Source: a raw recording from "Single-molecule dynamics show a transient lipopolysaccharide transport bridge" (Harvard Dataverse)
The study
The authors film single dye-labelled subunits (LptA, B, C, D or E) of the machine that carries LPS from the inner to the outer membrane of bacteria (inferred to be live Escherichia coli), under several induction and inhibition conditions.

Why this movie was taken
It is one of a set comparing cells with and without arabinose induction of an LptC-LptA fusion protein. This is an uninduced control (strain LT116). Grey spots are labelled LptB, the cytoplasmic ATPase of the inner-membrane complex; the label's identity is inferred from strain numbers, and the dye is unknown. TIRF lights only the cell side next to the coverslip. Cell outlines are not shown. No stimulus is recorded. The 150 frames, about 0.10 s apart (0 to 15.2 s), begin a 41 s recording. The field is a 30.7 µm square crop, enlarged to 0.080 µm per pixel, lightly smoothed, with a static background subtracted and fixed contrast; the brightest objects saturate. There is no bleach or drift correction. Spots can vanish by bleaching, blinking or leaving the lit zone, and some may be dye stuck to the glass.

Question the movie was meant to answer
How do individual LptB spots move or stay in place, and how long do they remain visible, when the fusion is not induced?

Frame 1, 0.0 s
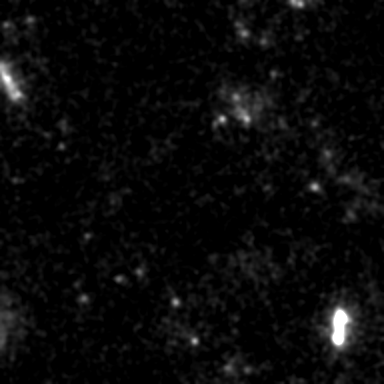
LptB is the cytoplasmic ATPase that powers LPS export. From earlier biochemical and structural work, two LptB subunits sit beneath LptF and LptG in the inner membrane, and their ATP cycle lifts LPS out of that membrane onto LptC. LptA then carries it across the periplasm to LptD/E in the outer membrane. An inner-membrane complex not joined to this bridge should diffuse along the membrane, whereas one docked through LptA to the far less mobile outer-membrane proteins should be held nearly still. LptB motion and dwell time may therefore report how often bridges form and break. This strain, without induction of the LptC-LptA fusion, provides the baseline.

At the start, labelled LptB is sparse: about a dozen or more separate, near-diffraction-limited spots of modest, varied brightness, compatible with single complexes carrying one or two dyes. Faint haze around some spots could be LptB moving during the exposure or lying deeper in the cell. Two elongated objects, one saturated and about 3 µm long, have the dimensions of an E. coli cell and are probably heavily labelled or damaged cells, so they cannot be read as single molecules. One frame cannot separate docked LptB from mobile LptB or from dye stuck to the glass; persistence and displacement must do that.

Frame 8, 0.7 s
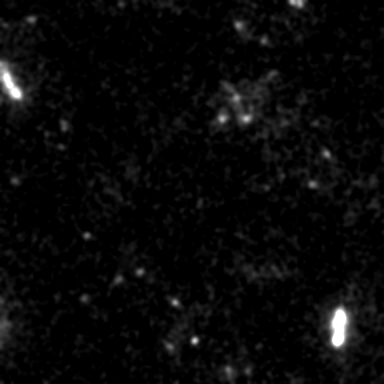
Most of the trackable LptB is held nearly still over this first 0.7 s. About ten spots, including the pair beside the hazy patch and the scattered ones in the lower part of the field, stay within roughly 0.2 µm of where they began. A freely diffusing inner-membrane complex would probably wander several tenths of a micrometre in that time, so these molecules are plausibly anchored through LptC and LptA to the outer membrane. Dye stuck to the glass would look the same, and slow diffusion is not yet excluded.

A second population is probably mobile: the haze around the pair rearranges from frame to frame without settling, as expected if LptB moves during each exposure. Near the top, the brighter signal changes between two positions about 0.7-0.9 µm apart. Both are lit together at 0.2 and 0.5 s, so at least two LptB are there, and which one is brighter changes. The lower right-hand spot nearly vanishes at 0.2 s and is back within about 0.3 µm by 0.4 s, so a brief loss of signal need not mean that LptB has left its bridge. By 0.6 s it lies about 0.4 µm away, so this LptB is more loosely confined than the pair.

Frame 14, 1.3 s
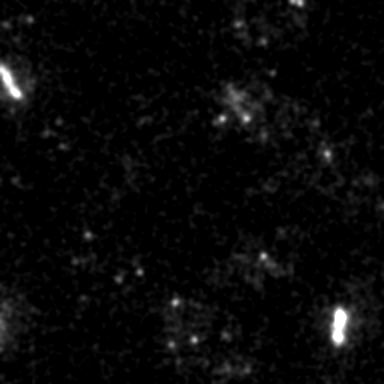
Several LptB molecules remain held in place, now for about 1.3 s. The pair beside the hazy patch and at least five lower spots have hardly moved, which strengthens the case for immobilization over slow diffusion. It still does not separate a docked LPS bridge from dye stuck to the glass.

The most informative change is in the diffuse patch left of the lower bright cell. Its signal shifts without a stable focus until 1.2 s, then a compact spot appears within it at 1.3 s. A mobile inner-membrane complex may have just been captured by LptA linked to the outer membrane, concentrating its light in one place. With only one frame, a chance pause or a dye switching on is equally possible, so the spot must persist to count as docking.

Elsewhere, the lower of two spots on the right fades after 0.7 s, reappears in place at 1.1 s, and is lost again by 1.3 s. That suggests blinking more than repeated release, and means visible time can underestimate bound time.

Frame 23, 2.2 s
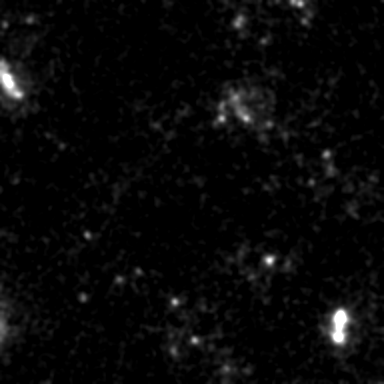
The LptB that came into focus at 1.3 s stays confined but not rigidly fixed. Its compact spot recurs at the same place to 2.2 s, almost losing its focus at 1.5 and 1.7 s before coming back brighter, and drifts only about 0.2 µm up to 2.0 s, so it was not merely a one-frame pause. It then shifts another 0.4 µm or so by 2.2 s while staying compact. Dye stuck to glass should not do that. A complex captured by a bridge and then slipping or being released would fit, as would slow diffusion without any bridge or a second LptB lighting up nearby. The two brief gaps could be blinking, or moments when the complex moved too fast to focus.

Other LptB appears only briefly. One spot beside the pair shows at 1.6 s, dims, and returns within about 0.3 µm at 2.0 s; one in the lower group lasts about 0.4 s. These could be short captures or blinking. On the right, a faint spot holds its place from about 1.8 s. Several lower spots have now stayed put for 2.2 s, so long-lived immobile LptB coexists with looser or shorter-lived confinement.

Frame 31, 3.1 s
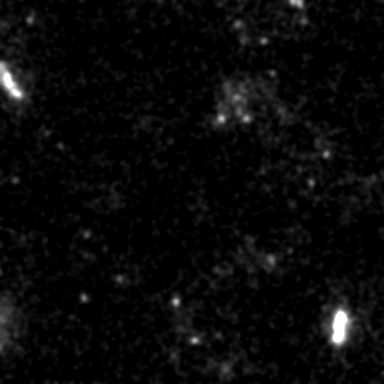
The LptB complex that came into focus at 1.3 s appears to lose its confinement. After its 2.2 s shift it stays at the new site, but its compact spot dims steadily over about 0.5 s and has no clear focus by 2.8 s. A broad haze, roughly 1-2 µm across, covers the same area at 3.0 s. Release from an LptA bridge would explain this, with the complex resuming diffusion in the inner membrane after about 1.4 s. One dye bleaching would normally end in a single step, so the gradual loss suits spreading, movement out of the lit zone or several flickering dyes better, although other mobile LptB already there could mask a step. A weak spot returns within about 0.2 µm at 3.1 s, which could be recapture at the same bridge or the dye recovering.

Elsewhere the long-held LptB does not let go. The pair by the hazy patch and at least four lower spots stay put to 3.1 s. The two faint spots on the right also hold position while flickering, so their fading is not release. One faint lower spot is lost after 2.8 s without visible movement, so bleaching or blinking is likely.

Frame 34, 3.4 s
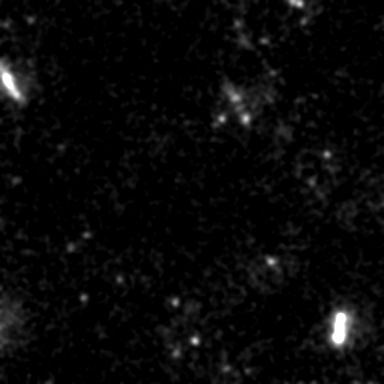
LptB comes back into focus where it seemed to lose confinement earlier. The weak signal blurs at 3.2 s, then sharpens and brightens at 3.3-3.4 s within about 0.2 µm of the same place. Recapture by the same outer-membrane-linked bridge would explain this, but so would one complex that stayed docked while its dye flickered, or a second labelled LptB binding there. The return to the same place makes the release suggested at 2.8 s less secure.

Two other LptB spots light at 3.2 s, each within about 2 µm of a long-held neighbour in the lower part of the field, and both last through 3.4 s. One returns within about 0.3 µm of a focus that was visible near 2.2 s, so blinking or slow wandering of one LptB fits it better than a new capture. The other is probably a new capture or a dye switching on; no approach path is seen. Inside the hazy patch, LptB sharpens at 3.3 s and is elongated again by 3.4 s, too brief to count as docking.

The long-held pair and the steady lower spots stay put. One lower spot nearly disappears at 3.2 s and recovers in place at 3.3 s, again favouring blinking over release.

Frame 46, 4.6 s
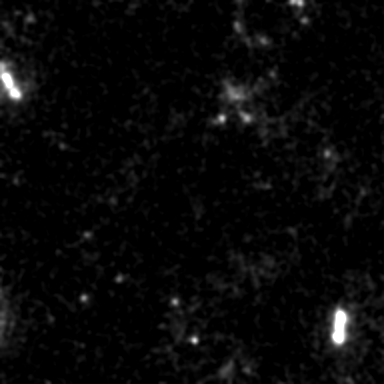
The LptB by the lower bright cell was loosely held once more and then lost. It moved about 0.35 µm by 3.6 s, brightened, and stayed within about 0.2-0.3 µm through 4.0 s. By 4.2 s the focus was gone, leaving a faint haze 1-2 µm across that was still visible at 4.6 s. Capture by an LptA bridge, then release into the inner membrane, would fit. But haze already surrounded the spot at 3.4 s, so the dye may simply have bleached or blinked among other mobile LptB. The shift also means the 3.4 s focus was not firmly docked at one fixed site.

Of the two faint lower spots lit since 3.2 s, one fades by 4.0 s but is dimly back nearby at 4.3-4.5 s, and the other is lost after 4.4 s, so their visible times of roughly 1 s understate or split any real dwell. The lower right-hand LptB vanishes, returns at 3.9 s, slides about 0.5 µm by 4.4 s while brightening and then fading. That is motion of a loosely confined complex, not just a dye blinking in place. The pair and about five lower spots remain held to 4.6 s, so brief and long-lived immobility still coexist.

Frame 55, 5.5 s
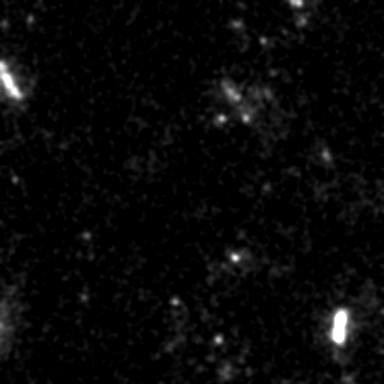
LptB appears to dock again within the haze left of the lower bright cell. The signal was diffuse at 4.6-4.7 s. A weak, elongated spot forms at 4.9 s, then sharpens and brightens through 5.3 s, staying within about 0.1 µm from 5.1 to 5.5 s with faint haze still beside it. Capture of a mobile inner-membrane complex by an LptA bridge would fit, with the residual haze from other mobile LptB. A dye recovering on an already docked complex is not excluded.

Long-held LptB is now being lost. Lower down, the brightest steady spot disappears between 5.3 and 5.5 s as another brightens about 2 µm away. This was not one complex jumping, because both spots are visible at 5.3 s. A second steady lower spot fades at 4.7 s and stays absent. Neither visibly moved before vanishing, so bleaching or blinking is at least as likely as undocking. Three other lower spots, one dimmer, and the pair remain fixed past 5.5 s.

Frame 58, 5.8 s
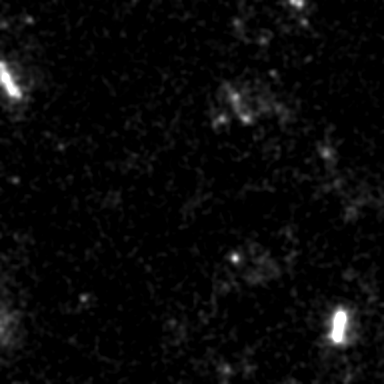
The LptB complex left of the lower bright cell stays immobile. It has now held within about 0.1 µm since 5.1 s, while the surrounding haze rearranges and by 5.8 s lies mostly 1-2 µm to one side. If both belong to one cell, held and mobile LptB coexist there, as expected when only some inner-membrane complexes are joined to LptA bridges. Haze persisting after a spot vanishes is therefore weak evidence that the spot was released.

Three lower spots go dark without visible travel: one dims at 5.6 s and is gone by 5.7 s, and two more are absent at 5.8 s. Bleaching or blinking could explain each, as could undocking followed by diffusion too fast to image, so these losses are not clean bridge lifetimes. Another spot lights for only one frame at 5.6 s, too brief to count as capture.

The pair, the right-hand spot and one lower-left spot remain fixed. Signal in the hazy patch beside the pair keeps changing shape, consistent with mobile LptB.

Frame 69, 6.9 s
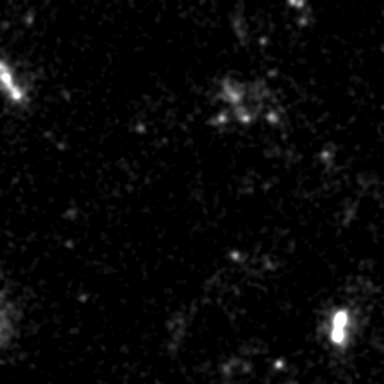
LptB becomes loosely confined beside the long-held pair. A weak focus emerges at 6.3 s about 2 µm from the nearer member, where mobile-looking haze lay at 5.8 s and where LptB had come briefly into focus at 5.1 s. It sharpens and brightens through 6.7 s but keeps jittering by about 0.2 µm between frames and covers about 0.5 µm by 6.9 s, several times more than the pair. Capture of an inner-membrane complex by an LptA bridge could begin this way, but slow diffusion within a small area fits the jitter better than firm docking, and a dye recovering is not excluded.

The LptB by the lower haze stays held for about 1.8 s, with slight movement and clear dimming only at 6.9 s, which is not yet release.

At the lower edge, LptB shows at 6.3-6.4 s, is absent at 6.5 s, and returns brightly in nearly the same place by 6.7-6.9 s. Blinking explains that more simply than repeated docking.

The pair, the right-hand spot and the dim lower-left spot have not left their sites. After nearly 7 s, they are either very stable bridges or dye stuck to the glass.

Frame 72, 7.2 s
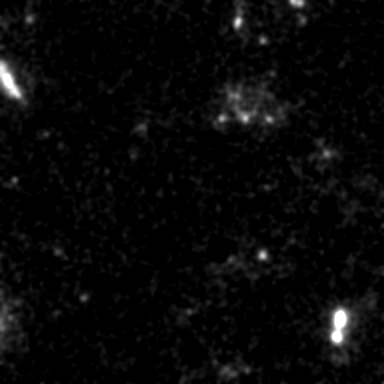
The LptB complex held by the lower haze since 5.1 s is no longer visible as a fixed focus. Its spot stays near its place through 7.1 s, then leaves only weak haze at 7.2 s, giving an apparent dwell of about 2 s. A different LptB sharpens about 2.3 µm away, where faint haze already lay. A jump that far in 0.1 s would need diffusion much faster than inner-membrane complexes usually show, so this is probably one loss and one gain: bleaching or undocking of the first, and capture or dye recovery of the second, which is not yet proven held.

Near the top, elongated haze narrows from 7.0 s into a bright focus that stays within about 0.3 µm. It forms on or beside a dim LptB that has held that position for most of the movie so far, and the site becomes about twice as bright. A second, mobile LptB has therefore probably stopped next to a fixed one, a possible capture by a neighbouring LptA bridge. The newer LptB beside the pair dims at 7.1 s and shifts about 0.3 µm, so it is loosely confined. The lower-edge spot is gone by 7.1 s without visible travel; the pair remains fixed.

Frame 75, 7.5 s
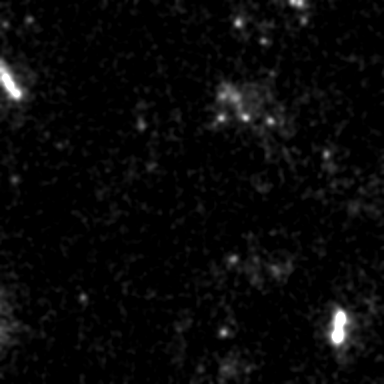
LptB by the lower haze has probably resumed a hold that I counted as ended. The focus that sharpened at 7.2 s dims in place and is gone by 7.4 s, too brief to establish docking. About 2.4 µm to its left, weak signal gathers into a compact spot by 7.4 s and stays put at 7.5 s. This seems to be the site held from 5.1 to 7.1 s, so the roughly 2 s dwell probably did not end cleanly. A blinking dye on a docked complex explains the return most simply, but recapture at the same LptA bridge is possible. Haze moving beside it suggests mobile LptB is still present.

Near the top, the captured candidate stays fixed as its elongated haze fades, strengthening the case for docking after about 0.5 s. The newer LptB beside the pair now also holds within about 0.2 µm. Another LptB appears lower down at 7.4 s without a visible approach, through binding or dye recovery.

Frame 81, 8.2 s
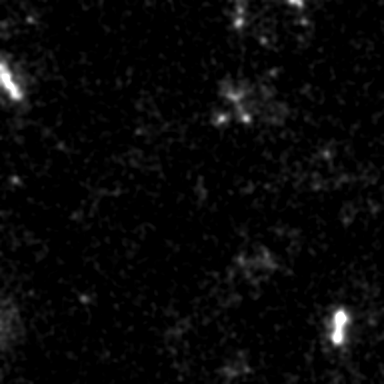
Two confined LptB complexes are lost near the end of this interval, and neither had been rigidly fixed. The one by the lower haze brightens and creeps about 0.4 µm toward the haze by 8.0 s, then goes from near its brightest at 8.1 s to weak, spread signal at 8.2 s. The drift argues against dye stuck to glass and suggests slow diffusion or a slipping bridge. Its abrupt end fits single-step bleaching or blinking, or release into the inner membrane; haze was there already, so it cannot decide.

The newer LptB beside the pair wanders about 0.4 µm, so its tighter hold at 7.5 s did not last. It dims at 8.1 s and leaves faint haze at 8.2 s, after about 1.5 s of loose confinement.

The top site falls at 7.9-8.0 s to about the brightness of the dim LptB that has been there since early on, while a focus shows about 1 µm away, then brightens again by 8.1 s. The second LptB there may have blinked or briefly moved off its fixed neighbour. The recent lower spot flickers out within about 0.3 µm. The pair and the dim lower-left spot remain fixed.

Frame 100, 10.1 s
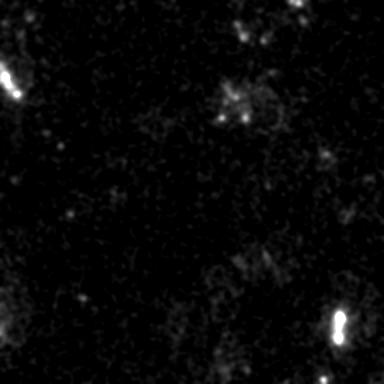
Near the top, a mobile LptB separates from one that stays fixed. The bright focus holds until about 8.6 s, then fades, leaving a dim LptB that keeps that site. At 9.3 s a bright focus shows about 1.2 µm away with the dim one still visible, smears into a streak between the two sites at 9.5-9.6 s, and is compact again at the second site by 9.7 s. A neighbouring spot stays fixed, so drift is excluded. An inner-membrane complex leaving one LptA bridge, diffusing and pausing near another would fit, and the streak suggests motion during the exposure. However, no continuous path joins 8.6 and 9.3 s, so another LptB may have lit up instead.

In the lower haze, a faint focus returns repeatedly at nearly the same place, without brightening, amid shifting haze. That suggests a flickering dye on held LptB or repeated short captures. The lower right-hand LptB, rarely seen since 4.4 s, shows again at 8.7-9.0 s close to its old site. A bright spot appears at the lower edge at 9.6 s with no visible approach and is still there at 10.1 s.

The pair, the right-hand spot and the dim lower-left spot remain at their sites past 10 s, and both members of the pair keep their brightness.

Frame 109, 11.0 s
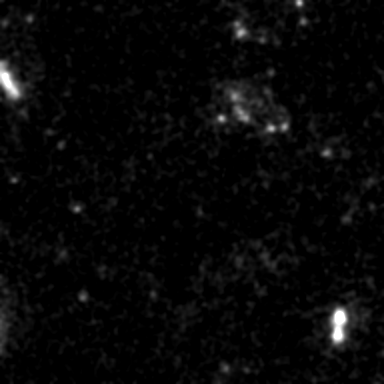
LptB probably becomes confined at an edge site about 3 µm from the right member of the pair. A compact focus forms there at 10.2-10.4 s, spreads and weakens by 10.6 s, then brightens in nearly the same place at 11.0 s. Repeated capture by one LptA bridge would fit, as would a flickering dye. A second focus about 1.1 µm away at 11.0 s is too new to call docked.

A dim LptB on the left shifts about 0.6-0.7 µm between 10.2 and 10.6 s, then stays put to 11.0 s while the spot below it does not move. That argues against stage drift and glass-stuck dye, and suggests slipping, recapture or slow diffusion that then paused.

The lower-edge spot disappears by 10.4 s with little visible travel. Near the top, the dim LptB keeps its site while a brighter one beside it, visible in most frames, ranges over roughly 0.7 µm. Fixed and mobile LptB therefore lie within about a micrometre of each other.

The left pair member and right-hand spot stay fixed; the right member elongates toward the haze, perhaps as mobile LptB passes.

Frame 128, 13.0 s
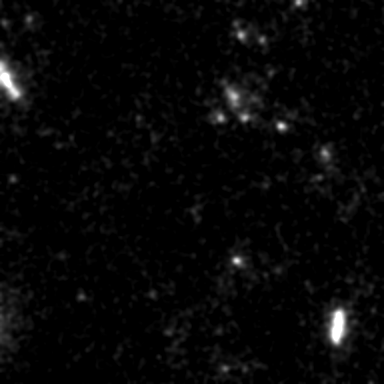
At the edge site two LptB behave differently: one keeps its place and the other travels away. The left focus, at its brightest at 11.3 s, moves about 1.4 µm along one line between 11.1 and 12.1 s, then lingers dimly there and is gone after 12.7 s. The right focus is weak at 11.3 s, bright by 11.8 s, nearly lost at 12.2-12.3 s, and then stays within about 0.2 µm from 12.4 to 13.0 s. Because both are lit together in many frames, one complex hopping between two LptA bridges is not needed. A slowly diffusing inner-membrane complex beside a held one with a flickering dye fits better.

In the lower haze, a bright compact LptB appears at 12.8 s and is still there at 13.0 s, a possible capture that must persist to count. The left dim LptB holds to about 12.8 s after its earlier slip, then disappears without travel.

Near the top, the mobile LptB closes on the dim fixed one, overlaps it at 11.8 s in a single brighter spot, and lies about 1.2 µm away by 12.6 s with the dim one still in place. Approach without lasting capture is the plain reading. The right pair member is compact again at its old site, so it stayed held; its partner and the right-hand spot also stay fixed, the latter amid changing haze.

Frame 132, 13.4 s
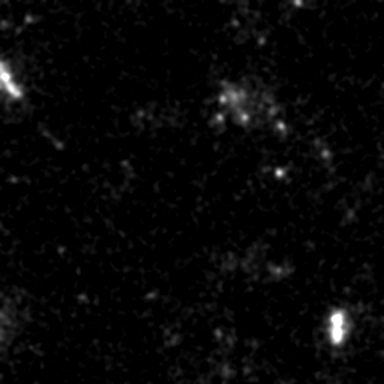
The possible LptB capture in the lower haze does not last. Its bright focus dims in place by 13.1 s and is gone by 13.2 s, while faint haze spreads 1-3 µm to one side. Release into the inner membrane would fit, but so would blinking or bleaching among mobile LptB already there, and the hold was too short to call docking.

Two new foci appear. Inside the hazy patch, LptB that was elongated through 13.2 s shows a compact spot at 13.3 s that stays put at 13.4 s, a possible capture of a mobile complex. Below the edge site, about 3.7 µm away, another LptB is weak at 13.3 s and bright in the same place at 13.4 s; with no approach path, binding and dye recovery are equally likely.

The edge LptB stays within about 0.1 µm as it dims. Near the top, one of the two foci fades without travel while its neighbour remains, again suggesting separate complexes. The pair and the right-hand spot remain fixed.

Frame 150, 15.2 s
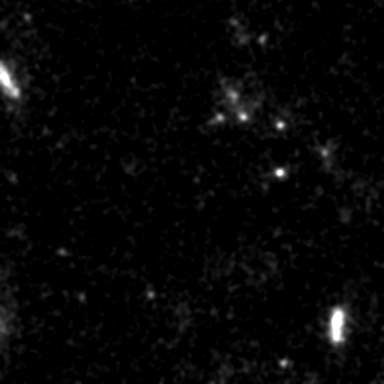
The two LptB complexes on the right of the patch are now convincingly held. The one that appeared below the edge site at 13.3 s stays within about 0.2 µm to 15.2 s, with a small shift and dip at 14.0 s before it returns and brightens. A docked complex with a fluctuating dye would fit. The edge LptB keeps to one site within about 0.1 µm, as steady as the long-held pair, and its former mobile neighbour is seen only as a weak transient focus near 13.5-13.6 s, so a single stable complex now dominates there.

Inside the hazy patch, the capture suggested at 13.4 s fails: the focus shifts about 0.5 µm by 13.7 s and is gone by 14.0 s. Signal there forms a streak toward the right pair member through 14.9 s, probably mobile LptB moving along the membrane. The lower haze loses its focus and stays diffuse.

A lower-edge LptB appears at about 15.1 s, after only a weak hint at 14.6 s, too new to call docked.

The pair and the right-hand spot keep their sites, apart from a slow shift of about 0.1 µm that all fixed spots share and that is therefore drift. Their dwells of about 15 s are minimum times, still compatible with stable bridges or glass-stuck dye, while mobile and briefly confined LptB persists in this uninduced control.

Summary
LptB is the ATPase that drives LPS out of the inner membrane. In other work, LptA links its complex to LptD/E in the outer membrane, and an inner-membrane protein tethered to outer-membrane proteins takes on their low mobility (shown for TolA, PMC5852019). Linked LptB should be nearly still, and unlinked LptB should diffuse.

Both behaviours appear here. From 0 s most trackable LptB was held. The pair beside the hazy patch, the right-hand spot and the dim lower-left spot kept their sites to 15.2 s; all fixed spots shifted together by about 0.2 µm, mostly after 10 s, which is drift. Most other lower spots were lost by 5.8 s, usually without visible travel. Diffuse, probably mobile LptB persisted in the hazy patch and lower haze, although cell autofluorescence or free dye could add to it. Within the lower haze, LptB formed temporary foci at 1.3-2.8 s, 3.3-4.1 s and 5.1-8.1 s, the last interrupted by dimming; of these only 5.1-7.0 s was a tight hold. Right of the patch, LptB was loosely confined at 6.3-8.1 s, another travelled about 1.4 µm at 11.1-12.1 s, and two foci were firmly held from 12.4 and 13.3 s. Near the top, a mobile LptB repeatedly came close to a dim fixed one and left. Docking and undocking could explain these changes, but blinking and bleaching remain possible.

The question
Partly answered. Without induction, LptB ranges from nearly fixed to loosely confined to diffuse. Fixed spots scatter by only 0.05-0.09 µm, no more over 0.5 s than over 0.1 s, as expected from position error alone. Loosely confined foci move about 0.15-0.2 µm per 0.1 s and about 0.3-0.6 µm per 0.5 s, so they are slowly diffusing, not docked at one point. The fixed pair and right-hand spot recur from 0 to 15.2 s, so their visible times are minimum values. Temporary foci usually last 0.5-3 s, and some outlast the movie. Visible time is not bound time, because dyes blink and bleach. Some fixed spots may be stuck to glass: the dim lower-left one has no cell-like haze around it, and in another uninduced field with cell outlines several steady spots lie off the cells. The pair and right-hand spot do lie in such haze. The effect of the fusion cannot be judged from this control alone.

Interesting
First, some compact LptB travels. One focus moved about 0.4 µm by 8.0 s, a left-hand spot shifted about 0.6-0.7 µm at 10.2-10.6 s while its neighbour stayed put, and the edge focus covered about 1.4 µm in a second beside a LptB that stayed. Bridges may slip, or these may be unbridged complexes diffusing slowly. Confidence is moderate that they move, low on why; two-colour tracking of LptB and LptD, with drift markers, would test it.

Second, LptB foci return to the same places, notably in the lower haze at 5.1-8.1 s and near the top, where a mobile LptB met a fixed one. These could be preferred docking sites, perhaps clustered LptD/E, or simply blinking dyes and chance overlap. Confidence is low; compare LptD positions with return rates, using fixed cells to measure blinking.

Third, held spots differ in brightness: the two right of the patch at 15.2 s are roughly three times as bright as the lower-left one. Complexes might carry one or two labelled LptB, since each contains two, or lie at different depths. Confidence is low; counting bleaching steps at known labelling efficiency would test this.

